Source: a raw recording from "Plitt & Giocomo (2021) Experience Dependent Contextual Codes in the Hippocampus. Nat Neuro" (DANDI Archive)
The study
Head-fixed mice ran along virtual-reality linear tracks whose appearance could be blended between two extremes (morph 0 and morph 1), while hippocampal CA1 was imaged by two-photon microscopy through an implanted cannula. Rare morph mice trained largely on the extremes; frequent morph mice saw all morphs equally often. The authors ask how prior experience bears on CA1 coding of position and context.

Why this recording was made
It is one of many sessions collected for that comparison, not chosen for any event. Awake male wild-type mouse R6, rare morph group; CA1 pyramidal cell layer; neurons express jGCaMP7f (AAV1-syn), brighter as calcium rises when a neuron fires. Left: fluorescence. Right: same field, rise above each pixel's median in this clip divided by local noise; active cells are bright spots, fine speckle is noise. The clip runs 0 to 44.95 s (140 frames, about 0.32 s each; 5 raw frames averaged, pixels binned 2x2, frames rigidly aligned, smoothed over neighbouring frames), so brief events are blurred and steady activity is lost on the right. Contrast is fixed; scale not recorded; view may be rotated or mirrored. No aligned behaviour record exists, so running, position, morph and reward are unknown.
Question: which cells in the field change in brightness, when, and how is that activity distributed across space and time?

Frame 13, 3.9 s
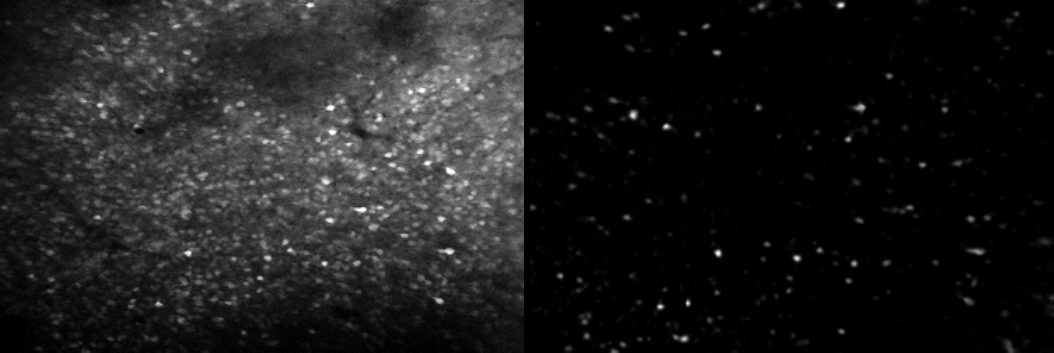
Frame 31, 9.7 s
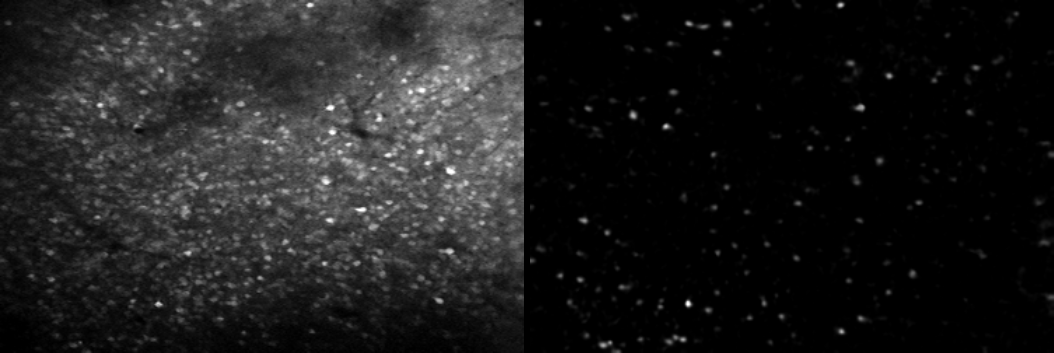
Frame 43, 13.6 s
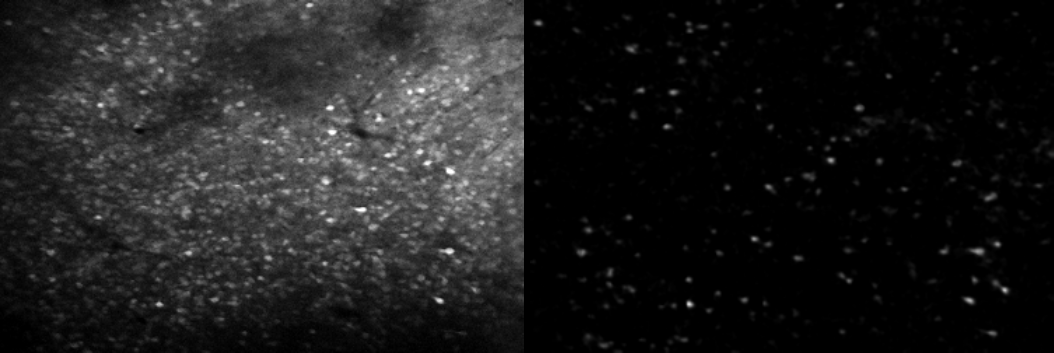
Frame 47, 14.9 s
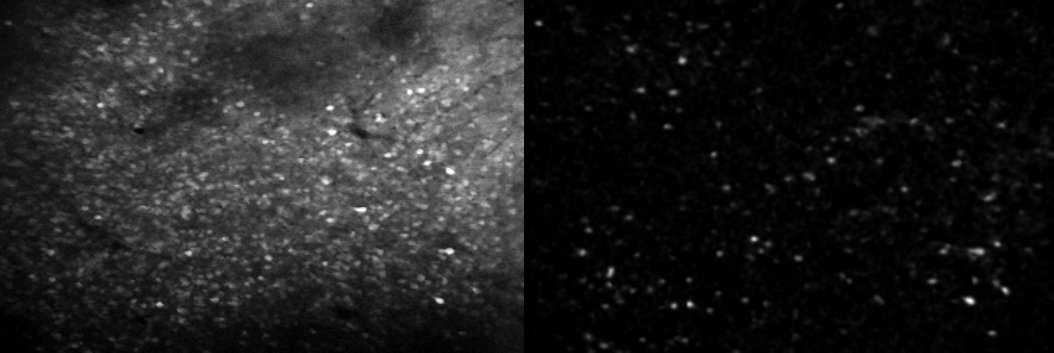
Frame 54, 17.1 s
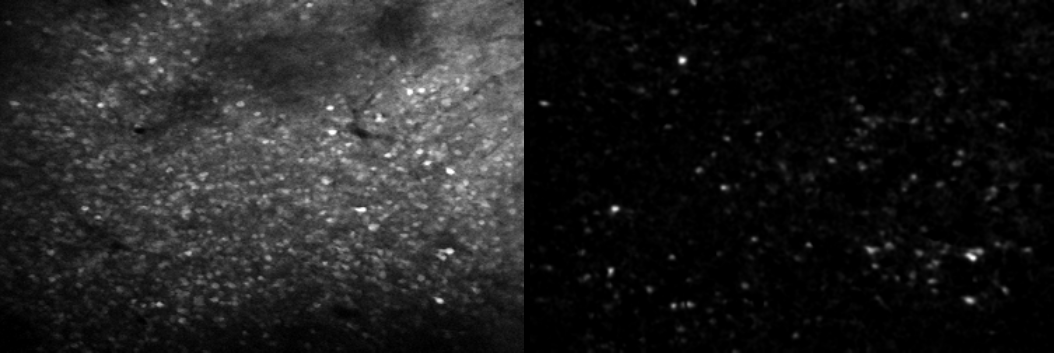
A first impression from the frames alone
The 13–17 s pattern looks like two overlapping ensembles: one shared with 3.6–6 s, the other with 39–45 s. Seen: three separated sources are active at about 3.6–6 s, fade, and are active again at about 12.6–17 s. They are the elongated source, the low soma and the lower member of the upper-right pair. At 39–45 s I find no comparable signal at any of these sites, although the low soma was among the strongest cells of the first episode. Their close neighbours do the reverse. The soma touching the elongated source and the upper member of the pair are strong at 16–18 s and return at 43–45 s, but were not evident at 3.6–6 s. The earlier notes treat the recurrence as one set; here adjacent cells split consistently between two sets. Inference: one set could follow context, speed, reward or pausing while the other follows position. Ordinary lap-to-lap unreliability could also drop these cells. They were picked by eye after the fact, so the grouping needs an unbiased test.

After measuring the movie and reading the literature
Cells said to drop out had fired again
Three of three hippocampal cells that seemed to skip the second pass of a repeated activity pattern did brighten again at about 41–43 s; the activity display hid them because it subtracts each pixel's clip median, which is high in cells that stay bright for long.

The reader proposed that cells active at 12.6–17 s form two sets: one shared with 3.6–6 s, the other with 39–45 s. The first half of the description holds. The elongated source, the low soma and a cell matching the lower member of the upper-right pair are active in both early episodes, and their close neighbours are near floor in the first and strong at 16–18 and 43–45 s.

The second half fails in 3 of 3 cells. In the fluorescence panel each brightens again at about 41–43 s with its own footprint, at 36, 30 and 13 times image noise. The right panel misses this because it subtracts the clip median, which is high in cells that stay bright for long. Rebuilding that panel from the left one shows the cause: a median baseline reproduces it (r=0.984) and hides the cells (3, 36, 0 of 255), while a 10th-percentile baseline reveals them (196, 255, 47). The returns are real but smaller than the earlier peaks, least convincing for the third cell, whose identity as the reader's cell is likely rather than certain.

Does the grouping hold across the field? By window averages it seems to: 27 of 91 cells active in both early episodes return, against 53 of 69 active only in the second. Most of the first group, however, were already bright and fading. Among cells with a fresh onset the figures are 14/22 and 74/103. A stratified test leaves a small deficit that is always negative (1 to 27 points) and nominally significant for some settings. That allows a weak dependence on recent activity, but not two sets, and slow indicator decay could produce it. Median hiding itself accounts for little of the population gap.

Nor do the three cells act together elsewhere. In rec_15970570, same mouse and field, the elongated source rises at the second inter-lap period (6 sd) while the low soma and third cell do not; a cell of the opposite set also fails. Ordinary unreliability is enough.

What recurs is probably a phase of the task. Across 607 matched cells, main 12–16 s resembles that movie's track end and inter-lap gap, 18–34 s follows its lap in order, and 42–44 s resembles the gap again (r 0.43–0.65; shuffles 0.16). The match to rec_15970567 is much weaker and supports only the gap. This clip has no behaviour record, so position, context and pausing are untested.

Track-start and track-end coding in CA1, and sequences into the teleport, are described in PMC12229899; nothing biological is left as new. The source paper could not be opened. Verdict: a display artefact for the absence, and mostly carry-over for the split.

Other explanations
1) Two ensembles, one tied to context, speed, reward or pausing (about 5%). For: window-level split; residual negative difference. Against: 3 of 3 defining cells return; about half or more A-and-B cells with fresh onsets return under most definitions; the three do not covary in 570. 2) Ordinary lap-to-lap unreliability: certainly present (98 of 166 fresh-onset cells return) and a likely account of the low soma and (958,163) in 570, but not of an absence here, since they did return. 3) A weaker return of cells with long prior activity (about 15%): allowed by the lower levels and the residual deficit; slow indicator decay and falling floors can also give it. 4) Bleed-through from a bright neighbour: against, since footprints are separate in difference images and the low soma has no bright neighbour. 5) Slow drift or bleaching: floors fall by 34–38 s, but drift cannot make local rises at 41 s.

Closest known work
Nearest opened: PMC12229899 (Sosa, Plitt & Giocomo 2025; passages read). Same: CA1 two-photon imaging in virtual tracks, subpopulations anchored to track or reward, track-relative coding densest at track start and end, sequences extending sparsely into the teleport; it uses a 20-s sliding maximin baseline, not a whole-clip median. Differs: many laps with behaviour. PMC13400744 (Sartorato et al. 2026; passages read): a subset of place cells modulated by behavioural state in immobility, close to the reader's proposed ensemble, which is not supported here. PMC8893323: not openable. PMC12712063: abstract only. Nothing biological is left as new.

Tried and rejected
Window-level overlap: significant but confounded by decaying activity. Right-panel thresholds: 12/77 vs 77/151, becoming 8/14 vs 64/101 with fresh onsets. Unstratified permutation gave p=0.16–0.89, which understated the deficit; the time-stratified test replaces it. A per-second table also went against a null: for onsets at 11–13 s, 8 of 19 A-active cells return although 74–79% of all cells in those bins do. Local demixing changed little (median correlation 0.98). Three other touching pairs at upper right were too weak to be the reader's pair. Level-based lag averages showed no useful peak.

